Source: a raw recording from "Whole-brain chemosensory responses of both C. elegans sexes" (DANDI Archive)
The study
Adult C. elegans hermaphrodites and males (NeuroPAL strain with GCaMP6s in all neuronal nuclei) were held in a microfluidic chip while food, pheromone, odour, salt, osmotic and toxic cues were flowed past the nose in random order, to compare chemosensory responses across the brain between the sexes.

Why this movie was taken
It is one recording of many, not chosen for what it shows, and may be uneventful. One adult hermaphrodite (20220327_h4) lies folded in a U-shaped trap. Left panel: whole field, head on the left (nose up), tail on the right, mid-body out of view; green is GCaMP6s (brighter means more calcium), magenta a calcium-insensitive red marker of neuronal nuclei. Small specks along the body can be gut autofluorescence. Right panel: the same head enlarged 2x, GCaMP6s alone in gray. The clip runs 0 to 59.77 s (160 frames, about 0.38 s apart); 800 mM sorbitol (osmotic stress) flows from 15.0 to 30.5 s, buffer before and after; first presentation of this stimulus in the recording. Each frame is a maximum projection of 23 smoothed planes, so depth is lost and nuclei can overlap. Contrast is fixed; motion and bleaching are uncorrected. Left-panel pixels are 0.4 µm.

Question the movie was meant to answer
Does calcium in head or tail neuronal nuclei change around the sorbitol pulse, and if so, where and when?

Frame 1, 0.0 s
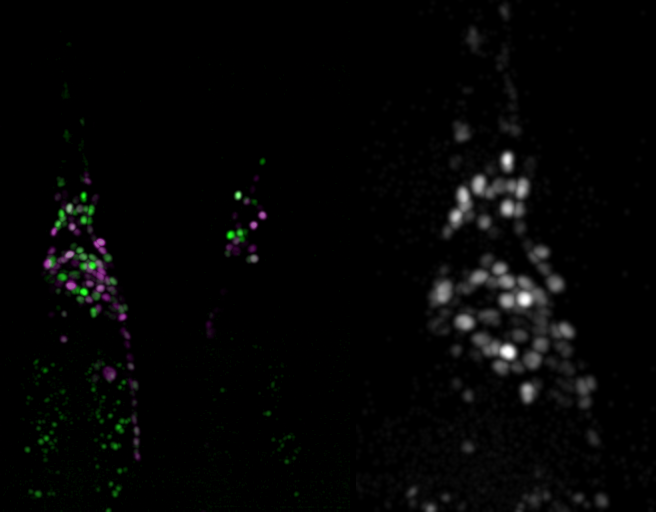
This is the nervous system of an adult hermaphrodite, in which nuclear GCaMP6s reports calcium in each neuron. The anterior ganglion lies ahead of a sparsely populated gap, where the nerve ring, the main neuropil, probably runs. Behind it are the crowded lateral, dorsal and ventral ganglia, and a file of nuclei continues from them as the ventral cord. A smaller cluster marks the tail ganglia. Puncta in the mid-body are probably gut granules rather than neurons.

Amphid sensory neurons have their cell bodies behind the ring and send dendrites to the nose. In other work, high osmolarity excites the nociceptor ASH, which drives command interneurons such as AVA to trigger reversal. The tail phasmid neurons can also respond to high osmolarity, and they oppose ASH in avoidance of the detergent SDS (PMC8045692). Sorbitol at the nose will test which neurons respond, and whether at onset, during the pulse or on removal.

For now the worm is in buffer, 15 s before the pulse. GCaMP6s is uneven: two nuclei behind the ring are brightest, several anterior nuclei and a few tail nuclei are fairly bright, and many are dim. Since expression, depth and overlap also set brightness, this frame gives only a baseline. A neuron can be called active only if its GCaMP6s changes and its calcium-insensitive marker does not, and I cannot name cells from position alone.

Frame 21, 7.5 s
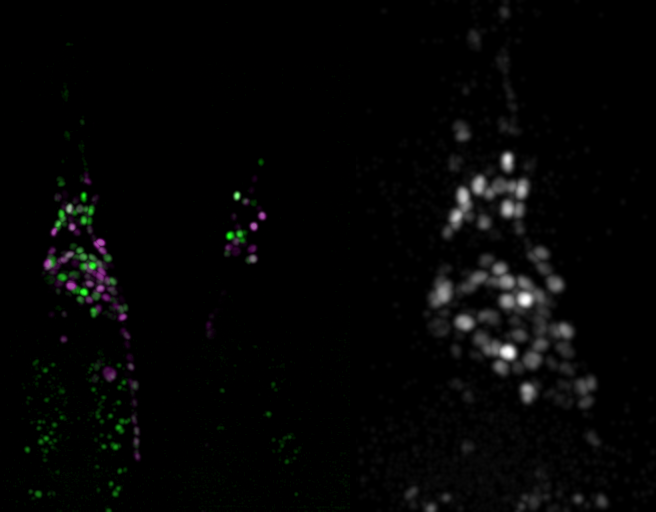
The nervous system shows no change in these 7.5 s of buffer that can be pinned on calcium, but the head tissue is already settling. One neuron at the front edge of the ganglia behind the ring loses about a third of its GCaMP6s, fading steadily from about 3 s. Its calcium-insensitive marker fades at least as much, so its nucleus is probably moving out of the imaged depth rather than falling silent. A neuron at the ventral edge of the head, just behind the ring, dims by about a sixth; its marker is overexposed, so calcium and movement cannot be separated there.

The two brightest nuclei, the anterior ganglion and the tail ganglia keep their levels. In other whole-brain recordings from restrained worms, command interneurons such as AVA and their partners switch on and off together spontaneously. No such switch is visible here, though the network may simply be staying in one state. The steady brightness of the two strongest nuclei fits tonic calcium or high reporter expression, and they reach the top of the display range, so a rise could be hidden.

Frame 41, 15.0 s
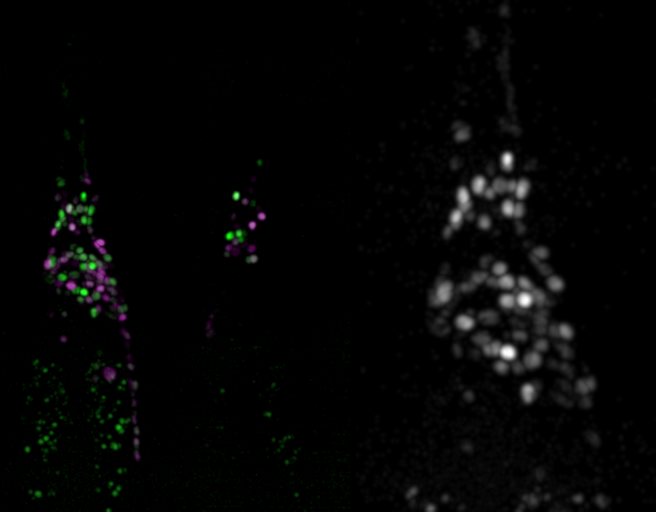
The nervous system reaches the start of the sorbitol pulse without a calcium event I can identify. The front-edge neuron behind the ring dims further, losing another fifth of its GCaMP6s, but its calcium-insensitive marker loses over a third, so the nucleus is still slipping out of the imaged depth. The ventral-edge neuron also fades slowly. Both declines began in plain buffer, so neither is caused by sorbitol. The head as a whole is still, and no group of nuclei has switched together. The two brightest nuclei have held their level for 15 s, without the decay expected after a single calcium transient, which fits tonic activity or strong reporter expression.

The lack of a response at 15.0 s says nothing yet about osmotic sensitivity, since sorbitol must first replace buffer at the nose. In other work, ASH's osmotic response depends on the TRPV channel proteins OSM-9 and OCR-2 in its sensory cilia; depolarisation must then raise calcium in the cell body and nucleus. Any onset response should appear in sensory neurons before or nearly together with their interneuron partners.

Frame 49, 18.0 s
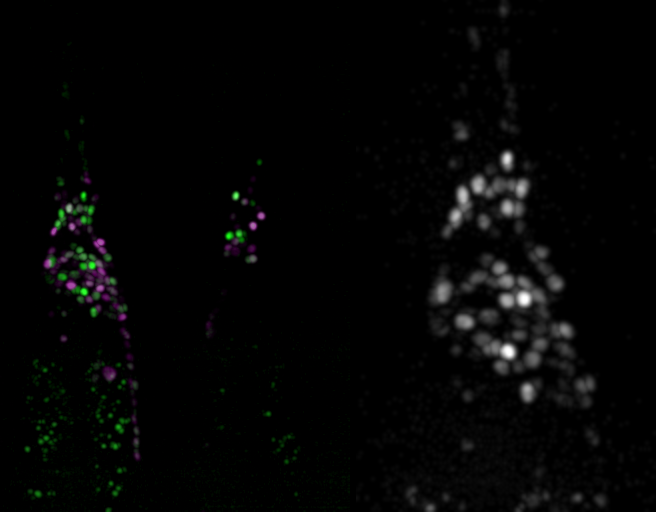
The worm's head feels the flow switch at once, but no neuron yet shows a clear calcium response. At about 15.4 s the head ganglia step by roughly 0.05 µm, and they then begin to slide slowly toward the nose, so the new fluid has acted mechanically on the animal. Similar small steps occur at the switch in recordings of other worms, including a buffer control, so the step itself is not an osmotic reaction.

As the tissue shifts, several nuclei change brightness. The most striking is a dim neuron near the ventral side behind the ring, whose GCaMP6s rises by about a third right after the switch. It would look like a textbook onset response, except that its calcium-insensitive marker rises by about the same amount, so the nucleus is probably moving into better view. The two brightest nuclei, the anterior ganglion and the tail ganglia hold their levels.

In other work, worms begin backing away about 1.2 s after meeting 1 M glycerol (PMC2996360), so ASH must signal within about a second. A large, prompt rise in a clearly separated nucleus would probably show by now; a weak or overlapped one could be missed.

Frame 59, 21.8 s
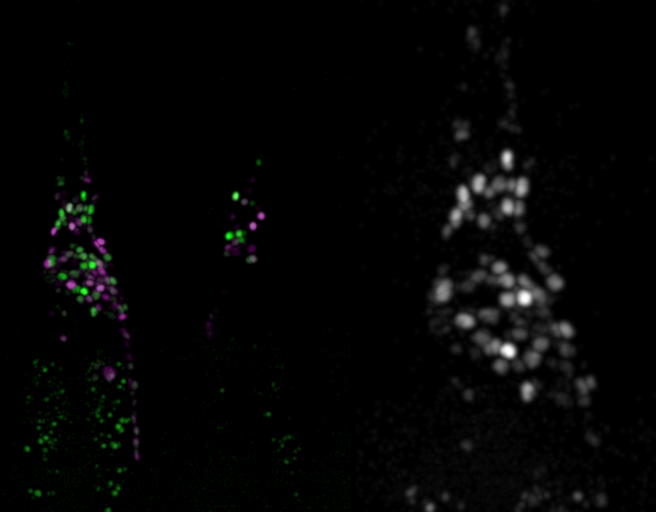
The head keeps sliding toward the nose under sorbitol, now by about 0.24 µm, while its neurons still show no calcium response that can be separated from this movement. The dim neuron near the ventral side behind the ring stays bright, and its calcium-insensitive marker continues to rise with it, so its calcium has probably not changed. Another ventral-side nucleus dims by about a third, again in both signals. The ganglia are probably tilting or shifting in depth as well as sliding, which brings some nuclei into view and hides others.

The slide is slow and directed toward the nose, unlike a quick backward withdrawal. Osmotic water loss from the tissue, drag from the denser fluid or muscle tension could each cause it. The two brightest nuclei and the tail ganglia remain steady, and no group of nuclei switches together, so any sensory signal has not visibly become a network-wide change. Habituation to sorbitol itself is unlikely on a first presentation, although earlier cues could have altered sensitivity.

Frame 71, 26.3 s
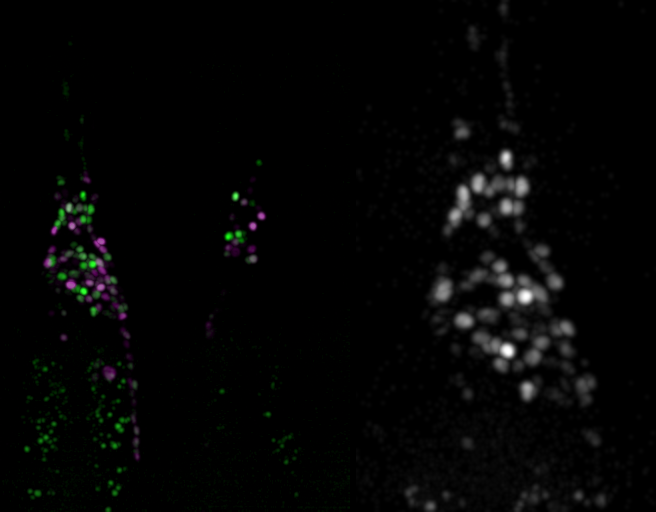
The head goes on sliding toward the nose more than 11 s into the pulse, reaching about 0.4 µm, with no calcium response that stands apart from it. The dim neuron near the ventral side behind the ring stays at its raised level in both GCaMP6s and the calcium-insensitive marker, and the front-edge neuron stays dim in both. The ventral-edge neuron, which had been fading since the first seconds, stays roughly level.

The movement began within a frame or two of the switch, so very slow delivery is now a poor explanation for the lack of a response. A weak response, or one hidden among dim and overlapped nuclei, becomes relatively more likely. Inhibition is not evident, because no nucleus dims more than its marker does, but a fall in an already dim neuron would be hard to see. If ASH is signalling, its drive has not visibly switched a group of neurons into a new shared state. About 4 s of sorbitol remain, after which its removal will test for an off response.

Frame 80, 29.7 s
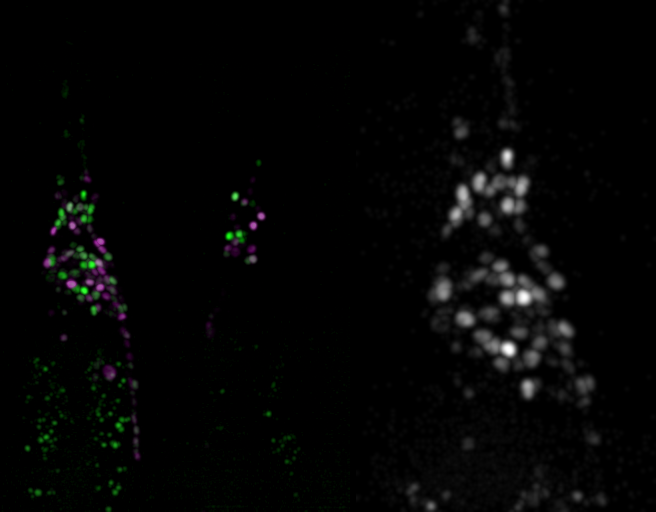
The head is now displaced about 0.5 µm toward the nose, the farthest so far, as the scheduled pulse nears its end. The anterior ganglion has moved slightly less than the ganglia behind the ring and the gut granules, so the tissue may be shortening a little as well as sliding. Two other worms given sorbitol slid about 0.4 µm over the same 15 s, whereas a buffer control and two odour recordings moved 0.2 µm or less along the body, so the slide is probably a physical effect of sorbitol. Water loss is one candidate: in other work, worms placed on 400 mM sorbitol shrink by about 15% almost at once (PMC11722301).

No neuron shows a calcium change that its calcium-insensitive marker does not share. The dim neuron near the ventral side behind the ring starts to dim again in both signals. ASH could still be active as a weak signal in a dim or overlapped nucleus. The two brightest nuclei reach the top of the display range, so their steadiness argues against a fall better than a rise. Return to buffer could reveal off-responding neurons.

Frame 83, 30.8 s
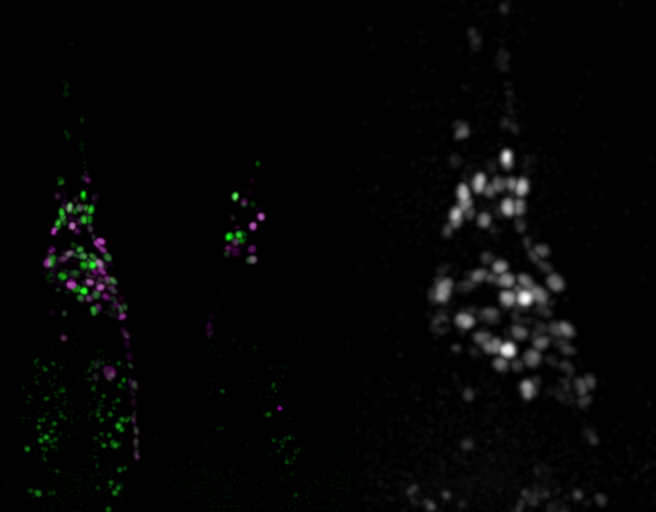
The head responds mechanically to the scheduled return to buffer: between about 30.4 and 30.8 s it springs back toward the tail by roughly 0.13 µm. The slide toward the nose thus stops on cue at sorbitol's removal, as it started on cue at its arrival. The dim neuron near the ventral side behind the ring drops back toward its starting GCaMP6s at the same moment. Its rise and fall frame the pulse closely, but its calcium-insensitive marker fell with it, so movement remains the better explanation. The front-edge neuron begins to brighten, in its marker more than in GCaMP6s. The two brightest nuclei and the tail ganglia hold their level.

It is too early to judge an off response, because nuclear calcium must still rise after buffer reaches the nose. In other work, ASH in microfluidic chips shows a second calcium peak when a hyperosmotic stimulus is withdrawn (PMC6062085), so the coming seconds matter.

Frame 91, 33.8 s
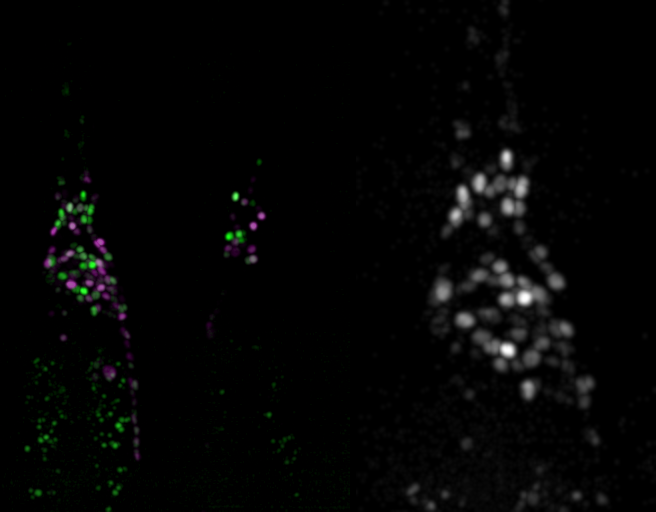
The nervous system shows no clear off response in the first 3.3 s after the scheduled return to buffer. The front-edge neuron behind the ring regains GCaMP6s, by about a quarter over these seconds. That could pass for an off response, but its calcium-insensitive marker climbs even more, so its nucleus is probably coming back into the imaged depth as the tissue relaxes. The dim neuron near the ventral side behind the ring is back at its level before the pulse, in both signals.

The head has paused about 0.36 µm nearer the nose than before sorbitol, so most of the slide outlasts the stimulus. Tissue that lost water would recover slowly, but so would a body that had slipped in the trap. A strong, prompt rise in a separable off-responding neuron would probably have begun to show by now. A weak signal in a dim or overlapped nucleus remains possible. No large group switches together.

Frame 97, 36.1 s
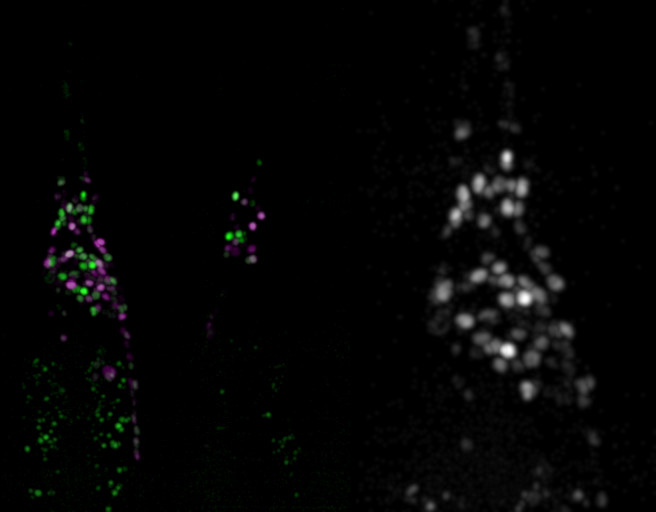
The front-edge neuron behind the ring brightens strongly in GCaMP6s, by about half since 33.8 s, but its calcium is probably not what changes. Its calcium-insensitive marker rises in step until it overexposes, so the nucleus is most likely moving back into the imaged depth. A dim nucleus ahead of the anterior ganglion makes the same point: its GCaMP6s rises by nearly half while its marker rises almost fourfold, which only movement or overlap can explain.

These shifts come about 5 s after the scheduled switch to buffer, while the head is creeping back toward its starting place. A neuron excited by sorbitol's removal would instead brighten in GCaMP6s alone. None of the separable nuclei does so. The two brightest nuclei and the tail ganglia stay unchanged and no large group switches together, so I see no off response in ASH or any other cell, though weak or overlapped signals remain possible.

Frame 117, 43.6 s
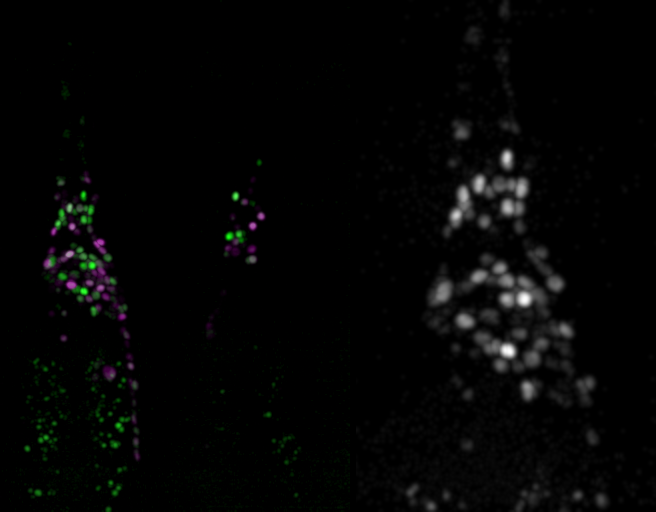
The nervous system stays without a clear calcium response, now about 13 s after the scheduled return to buffer. The front-edge neuron behind the ring remains bright throughout this interval, and so does its calcium-insensitive marker; a nucleus that has settled back into view explains both. The dim nucleus ahead of the anterior ganglion keeps its raised marker too, while its GCaMP6s eases only slightly. The ventral-edge neuron just behind the ring fades a little further, but the overexposed core of its marker also shrinks, so calcium and movement cannot be told apart.

The head is easing back, with about 0.2 µm of its slide toward the nose remaining. The two brightest nuclei, the anterior ganglion and the tail ganglia hold their GCaMP6s levels, with no group switching together. A strong off response, or a late onset response, would probably be visible by now. Sorbitol either evoked only weak or hidden activity, or failed to excite the nociceptors despite acting physically on the head.

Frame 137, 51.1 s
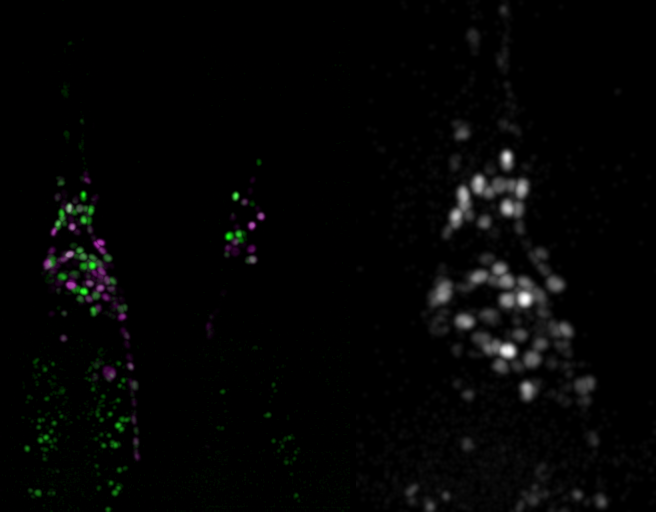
The nervous system shows no separable calcium change more than 20 s after the scheduled return to buffer. From 43.6 to 51.1 s the front-edge neuron behind the ring stays bright with its marker, dipping only slightly. The dim nucleus ahead of the anterior ganglion fades, its marker by about half and its GCaMP6s by less, so it is probably moving away again as the head settles. The ventral-edge neuron continues its slow fade. The two brightest nuclei and the tail ganglia are steady.

Spontaneous network switching has also been absent for 51 s, which is fairly long compared with other recordings of restrained worms. One possibility is a quiescent bout: adults in microfluidic chambers can fall into sleep-like states with widespread low neural activity (PMC6834590). In sleeping adults, ASH still answers an aversive chemical fully while the AVA response is smaller and delayed (PMC7939084). Sleep could therefore explain a silent command network, but not a silent ASH. This remains a guess, because changes in dim or overlapped nuclei could still be hidden.

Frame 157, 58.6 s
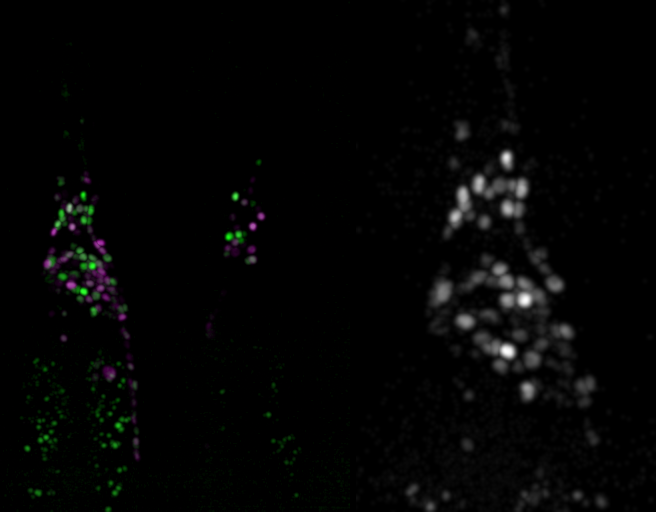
The front-edge neuron behind the ring dims again, losing about 40% of its GCaMP6s from about 51 s to 58.6 s, but this is probably not the end of an active period. Its calcium-insensitive marker falls by more than half over the same seconds, so the nucleus is most likely slipping out of the imaged depth once more. Its close neighbours and the two brightest nuclei hold their level, which shows that a single nucleus can fade by movement while those beside it look still. This happens because the ganglia are layered, and a neuron at the edge of the imaged depth is lost first.

The fade comes in steady buffer, as the whole head settles back to within about 0.1 µm of its position before the pulse, so it needs no sensory cause. The anterior and tail ganglia stay unchanged, and no sorbitol-locked or network-wide calcium response is visible.

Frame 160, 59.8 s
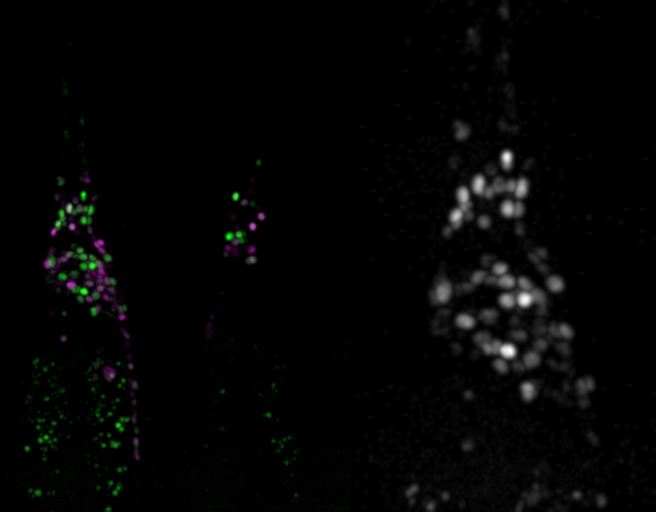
The nervous system ends the movie in nearly the same calcium pattern it began with, and nothing changes beyond flicker in this last 1.2 s. The front-edge neuron behind the ring stays dim, as does its calcium-insensitive marker. The two brightest nuclei, the anterior ganglion and the tail ganglia hold their GCaMP6s levels, apart from slow bleaching.

Across the minute, I saw no calcium response locked to sorbitol's arrival or removal, in head or tail. What did follow the pulse was the body: the head slid about 0.5 µm toward the nose during sorbitol and drifted most of the way back afterwards. That does not show the worm is insensitive to osmotic stress. ASH could have responded weakly in a dim or overlapped nucleus, and its drive may not have spread to the command interneurons. Telling these apart would need identified neurons, traces followed in depth for single nuclei and repeated pulses.

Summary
Amphid sensory neurons sense chemicals at the nose and pass signals to interneurons in the nerve ring; nuclear GCaMP6s reports their calcium with some delay. In other work, high osmolarity excites ASH and drives avoidance. Here no neuron shows a calcium response that can be separated from movement. The two brightest nuclei, most of the anterior ganglion and the tail ganglia hardly change for 60 s beyond slow bleaching, and no large group switches together.

The clearest sorbitol-locked event is mechanical. The head slides toward the nose from about 15.4 s, reaches about 0.5 µm by 30 s, springs back by 0.13 µm at the return to buffer and recovers most of the rest by the end. Several nuclei brighten or dim as the tissue shifts, but the calcium-insensitive marker changes with them.

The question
The movie gives no evidence of a calcium change tied to sorbitol. Two head neurons could be mistaken for responders. A dim one near the ventral side behind the ring rises by about a third at 15 s, stays up through the pulse and drops at 30 s. One at the front edge behind the ring is bright at 0 s, dim from about 10 to 31 s, bright from 36 to 51 s and dim again by 58 s. In both, the marker rises and falls at the same times and by at least a similar amount. Across head nuclei, GCaMP6s and marker changes at both switches correlate strongly (about 0.8). Tail nuclei show no response. A lasting 30% rise would have stood out in most nuclei that can be told apart; weaker, brief or overlapped responses, including in ASH, remain possible, as does a rise in the two overexposed brightest nuclei. One pulse cannot show insensitivity.

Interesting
1. The slide is probably caused by sorbitol: two other worms slid about 0.4 µm during it, whereas a buffer control and two odour recordings moved 0.2 µm or less along the body. Water loss, fluid drag or muscle tension could cause it. An osmotically neutral fluid of equal viscosity, or a worm with paralysed muscle, would separate these.

2. A neuron at the ventral edge just behind the ring loses over half its GCaMP6s, starting before the pulse, levelling during it and fading again afterwards. Its marker is overexposed and its bright core shrinks too, so a calcium fall is possible but unproven. Following it in depth against an unsaturated marker would decide.

3. The network stays in one state for a minute. In sleeping adults ASH still responds fully while AVA is weakened (PMC7939084), so quiescence could explain a silent command network but not a silent ASH. This is a guess; a longer recording with identified ASH and AVA would test it.

